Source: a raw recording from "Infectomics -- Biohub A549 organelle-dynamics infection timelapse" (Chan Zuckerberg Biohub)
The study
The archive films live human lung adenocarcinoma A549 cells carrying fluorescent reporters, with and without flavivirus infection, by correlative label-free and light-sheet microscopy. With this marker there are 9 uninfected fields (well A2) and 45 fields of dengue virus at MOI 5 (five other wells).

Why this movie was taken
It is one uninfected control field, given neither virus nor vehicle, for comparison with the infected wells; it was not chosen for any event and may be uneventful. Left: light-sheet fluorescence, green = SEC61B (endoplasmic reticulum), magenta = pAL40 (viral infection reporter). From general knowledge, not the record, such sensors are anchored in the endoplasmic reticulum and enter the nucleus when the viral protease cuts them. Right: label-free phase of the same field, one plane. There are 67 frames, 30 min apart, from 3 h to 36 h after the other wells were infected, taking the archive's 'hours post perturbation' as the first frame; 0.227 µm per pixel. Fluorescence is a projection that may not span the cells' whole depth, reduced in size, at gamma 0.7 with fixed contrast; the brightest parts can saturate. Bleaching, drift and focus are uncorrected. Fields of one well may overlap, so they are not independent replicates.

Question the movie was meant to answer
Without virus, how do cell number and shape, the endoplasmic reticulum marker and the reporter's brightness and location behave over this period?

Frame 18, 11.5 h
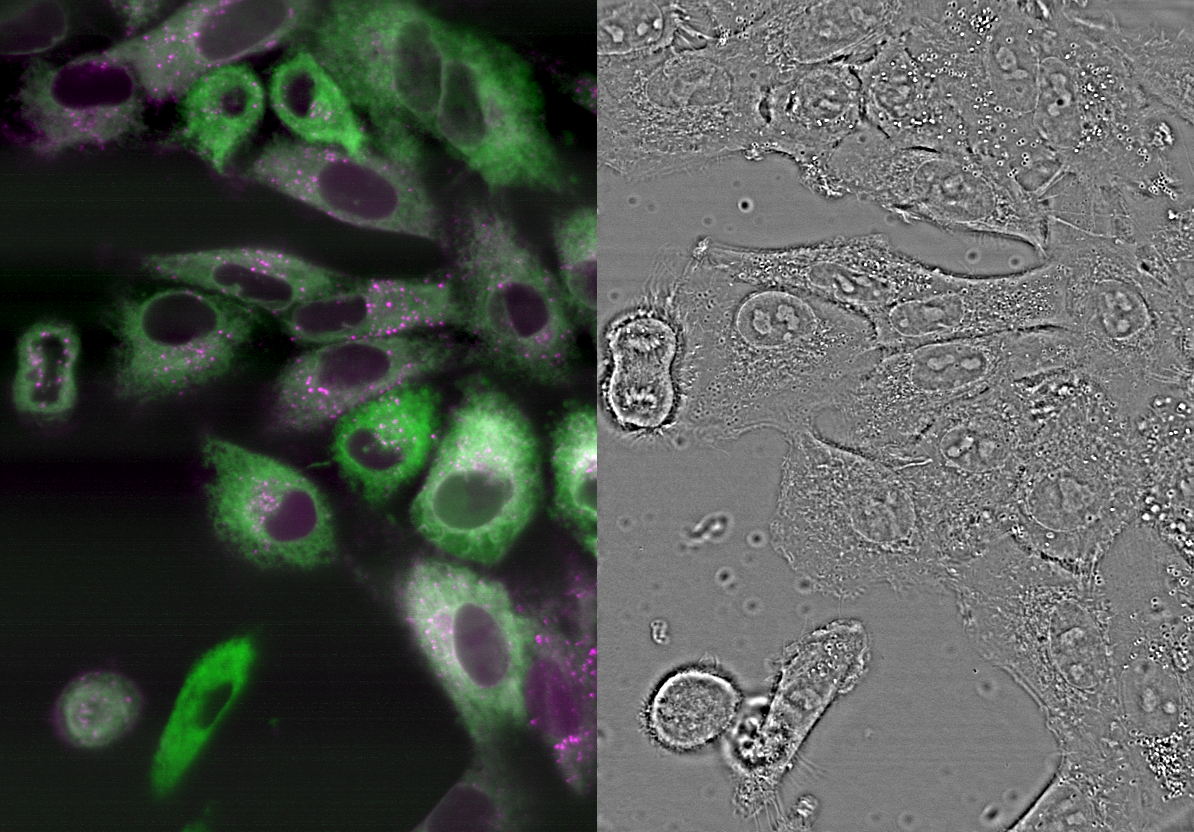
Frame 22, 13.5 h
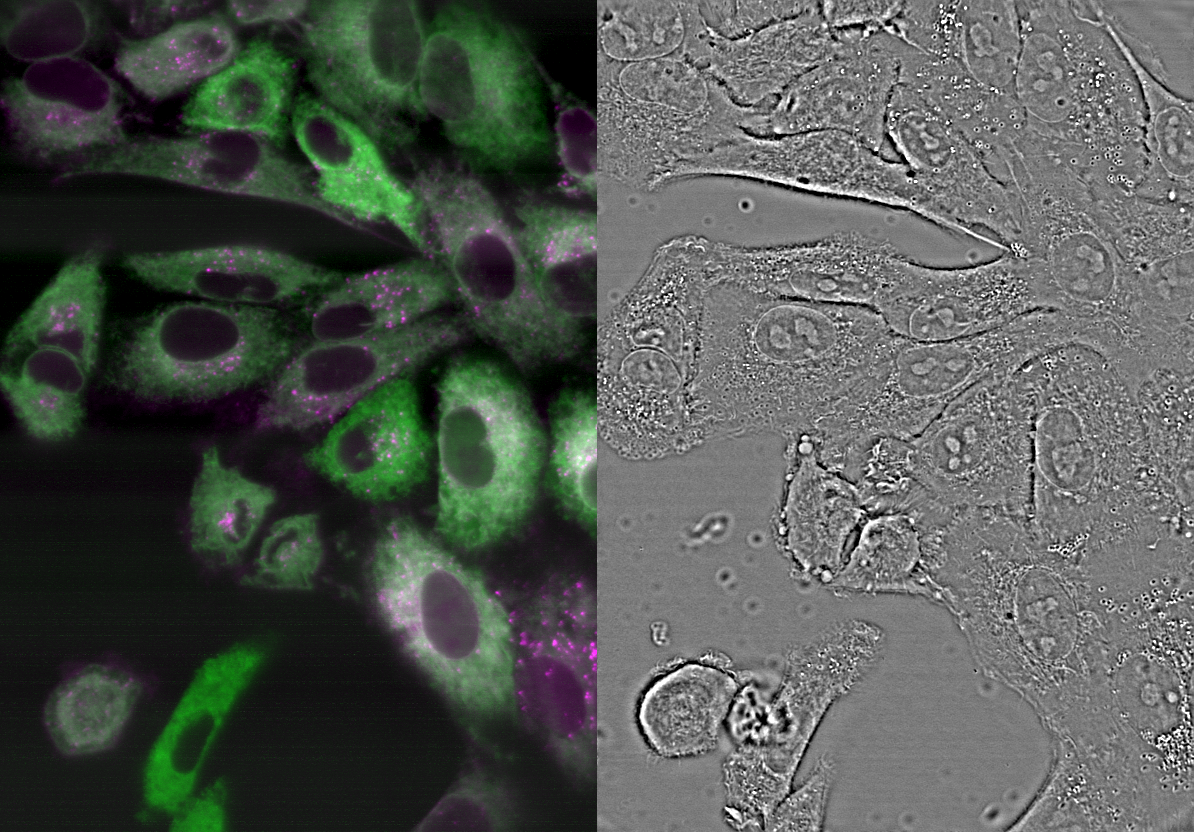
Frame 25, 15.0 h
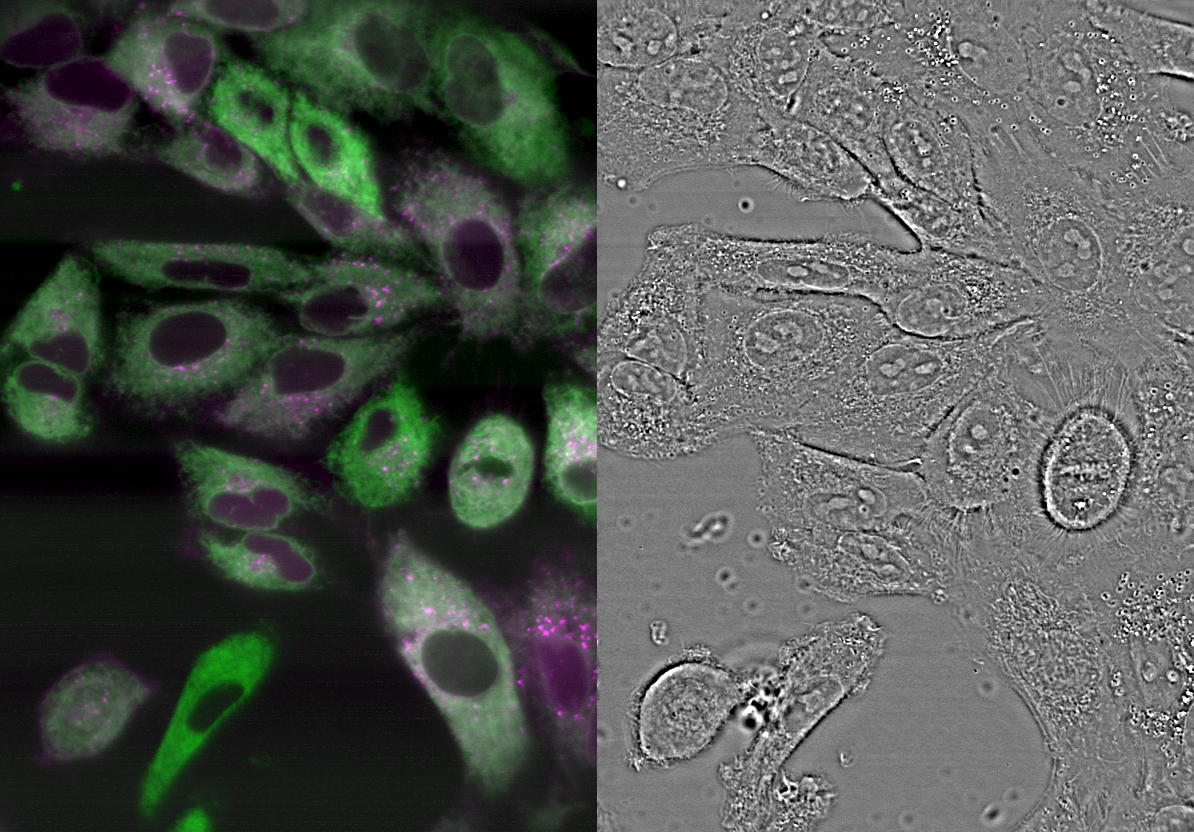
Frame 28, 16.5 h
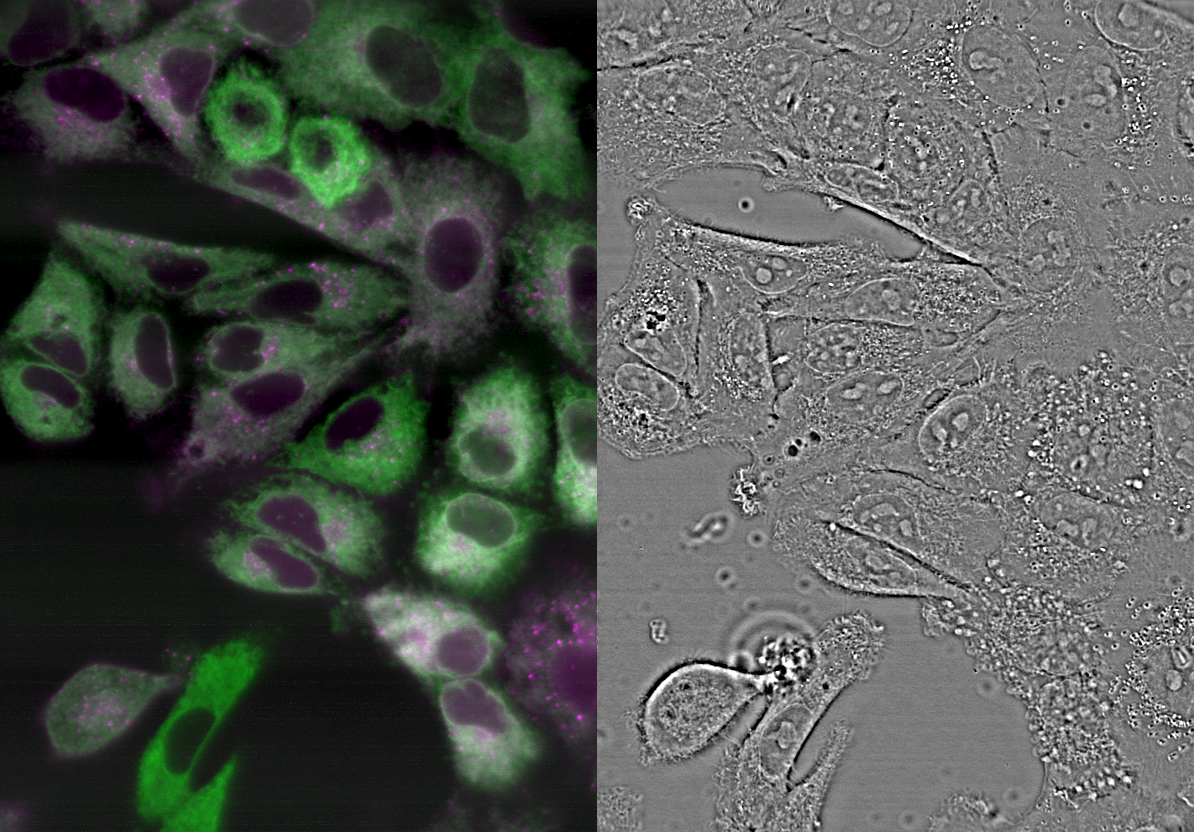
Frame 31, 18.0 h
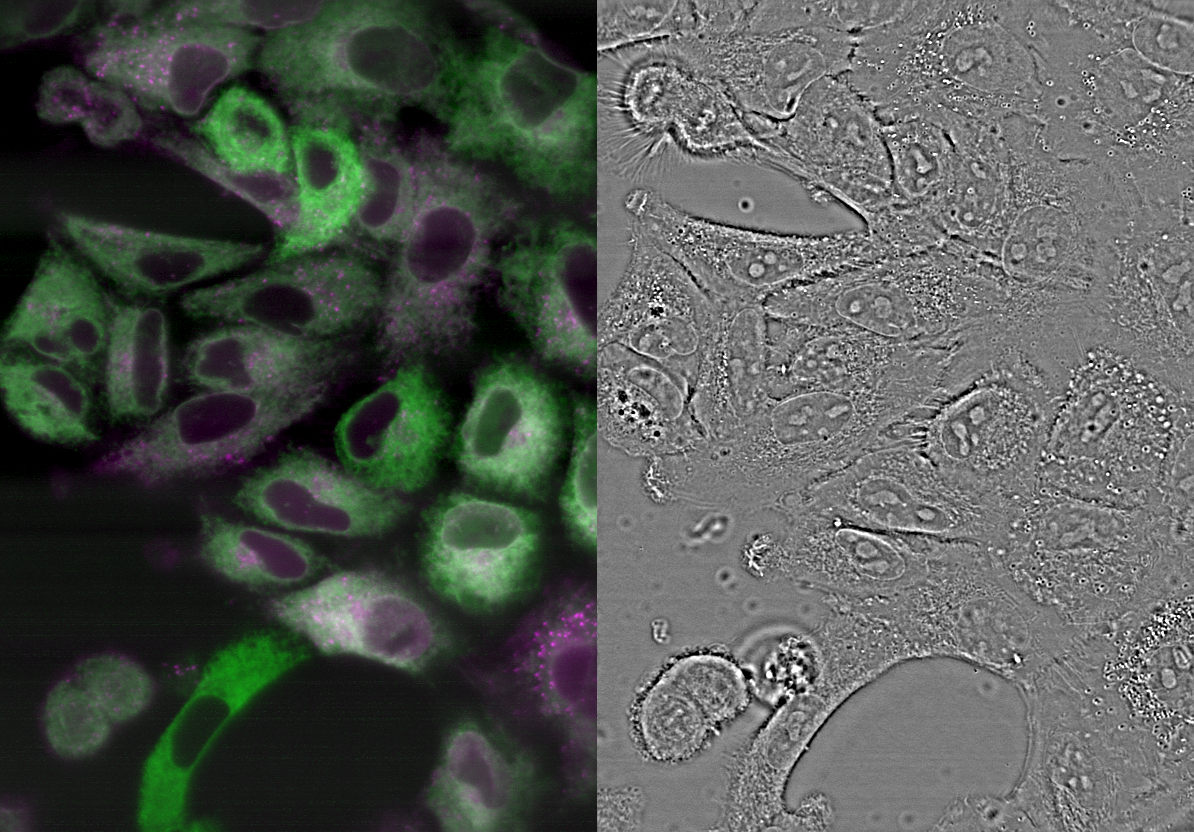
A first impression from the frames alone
Nuclear reporter drops before the ER rim of the nucleus is lost at mitotic entry. Frames: the weak nuclear reporter is steady to 14.5 h and about 40% lower at 15.0 h while SEC61B still outlines an oval nucleus. By 16.0 h both daughter nuclei have regained it. Nuclear SEC61B haze shows no matching drop, which argues against simple focus loss. Established: pores disassemble and leak before the envelope is fully removed. Inference: a small soluble reporter pool acts as an accidental permeability sensor. Dilution in a swelling nucleus is an alternative.

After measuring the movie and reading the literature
Nuclear reporter escapes as nuclear envelope opens for mitosis
In one uninfected dividing cell the weak reporter signal inside the nucleus dropped within one frame to the level expected from cytoplasmic blur, while endoplasmic reticulum still surrounded an oval nuclear space, and it returned in both daughters, as expected when the nuclear envelope becomes leaky at the start of mitosis.

When a human cell divides, its nuclear envelope becomes permeable and soluble protein held in the nucleus spills into the cytoplasm. The first reader saw weak nuclear reporter fall in one uninfected cell while endoplasmic reticulum still outlined the nucleus, and proposed a leak preceding breakdown.

First, what could not be tested: there is no nucleoporin, lamin or chromatin marker, frames are 30 min apart, and a test of whether the lost reporter appeared in the cytoplasm failed. Pore opening is therefore inferred.

The drop is real in this cell. Nuclear reporter holds at 191-201 for four frames, then is 112 at 15.0 h, a 43% fall; nuclear SEC61B falls about 17% and perinuclear reporter does not fall. Other tracked nuclei in the field change x0.92-1.23. Corrected for haze using SEC61B, the pool goes from 84 to about zero. Area rises 15%, too little for simple dilution unless depth also changed. Both daughters regain the signal by 16.0 h.

Leakage through an opened barrier is the best account, but "before breakdown" is not shown. ER can outline the region around an early spindle, and in the same frame the phase image has lost nuclear outline and nucleoli, with cytokinesis 30 min later.

The loss is clear in 2 of 22 usable uninfected mitotic entries: this cell and field_A_2_001001 frame 46 (43 to 5). A third, field_A_2_000000 frame 26, drops partly. The other 19 show no comparable loss, nor do 4 of 4 usable entries in one dengue field. A brief window sampled every 30 min would give such rarity, but the cells were hand-picked from one well. The first reader's comparison cell shows no early drop.

Artefacts matter. The fluorescence is a projection that may omit depth, so cytoplasm above or below contributes to nuclear values. Subtracting the black point exaggerates proportional drops, particularly 43 to 5. The boundary profile is averaged, so local gaps would be hidden. Some interphase nuclei also drop, to 0.58 raw and 0.26 haze-corrected; this covers the partial case. Projection alone is unlikely for the main cell because one channel falls far more, division follows and the signal returns.

Published work already uses this event: escape of GFP-LacI-NLS defines breakdown in U2OS cells, with envelope remnants persisting, and an mCherry-NLS falls about fourfold in HeLa. The archive has no paper. What remains is a practical caution: in these cells nuclear reporter can dip at mitosis without any viral cause.

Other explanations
1. Focus, haze or projection change (about 5% for the main cell). For: nuclear SEC61B fell about 17%; interphase nuclei can drop comparably in raw signal (0.58-0.62) and to 0.26-0.43 haze-corrected. Against: perinuclear reporter did not fall, neighbours were stable, the corrected pool reached zero, mitosis followed, daughters recovered.
2. Dilution by nuclear swelling alone (about 4%). Area +15% would be about +23% volume if isotropic, predicting about 0.81 against 0.57 raw (inference); depth was not measured. In the second clear cell area fell 12%.
3. Bleaching or degradation (about 2%): one cell, one frame, back within 1 h.
4. A distinct pore leak before breakdown, as proposed (about 10%, counted inside the preferred explanation): not separable at 30-min spacing, and the cells with clear loss look later rather than earlier in phase.

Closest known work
Nearest: PMC6634967 (passages opened). In human U2OS cells NEBD is timed by GFP-LacI-NLS spreading out of the nucleus, and envelope remnants with an actin network persist soon after. Same event and readout; differs in cell line, reporter and minute-scale imaging, and it calls this moment NEBD.
PMC5778756 (passages opened): in HeLa cells envelope permeabilisation lowers MS2-mCherry-NLS concentration about fourfold. Same direction, adequate size; differs in using a dedicated NLS marker.
PMC9640912 (passages opened): FlavER, an ER-anchored NLS reporter freed by flavivirus protease, in U2OS; translocation not seen in mock cells. The passages retrieved do not describe mitotic loss. Whether pAL40 resembles it is unknown.
PMC11203561 (passages opened): ER-to-nucleus protease sensor; nothing on mitotic release in the passages retrieved.
PMC7289584 (passages opened): review of metazoan NEBD and its mitotic kinases.
PMC12495482 (abstract only): a fenestrated ER envelope surrounds the C. elegans meiotic spindle, so an ER outline is not proof of a closed nucleus.
Left as new: only that this archive's reporter happens to show the event in A549 cells.

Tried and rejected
Seeded segmentation clipped or failed on several nuclei; basin segmentation used instead. Raw-drop screening gave many hits in non-dividing nuclei from focus, haze or tracking. Phase detectors for rounding cells gave many false events, so mitoses were picked by eye; the list is not exhaustive and 9 listed entries had no nucleus link and 7 no history. Usable set: 26 entries, 22 uninfected. It includes weaker or odd values: haze-corrected 0.75 (field_A_2_000000 frame 56, raw 1.31), 0.77 (field_A_2_002001 frame 16, raw 0.71 with SEC61B at 0.17, likely haze) and 3.35 (field_A_2_001001 frame 18, unexplained). The cytoplasmic conservation test gave empty masks. The first daughter measurements were mis-placed and replaced. A search for mitotic loss of protease sensors found none.

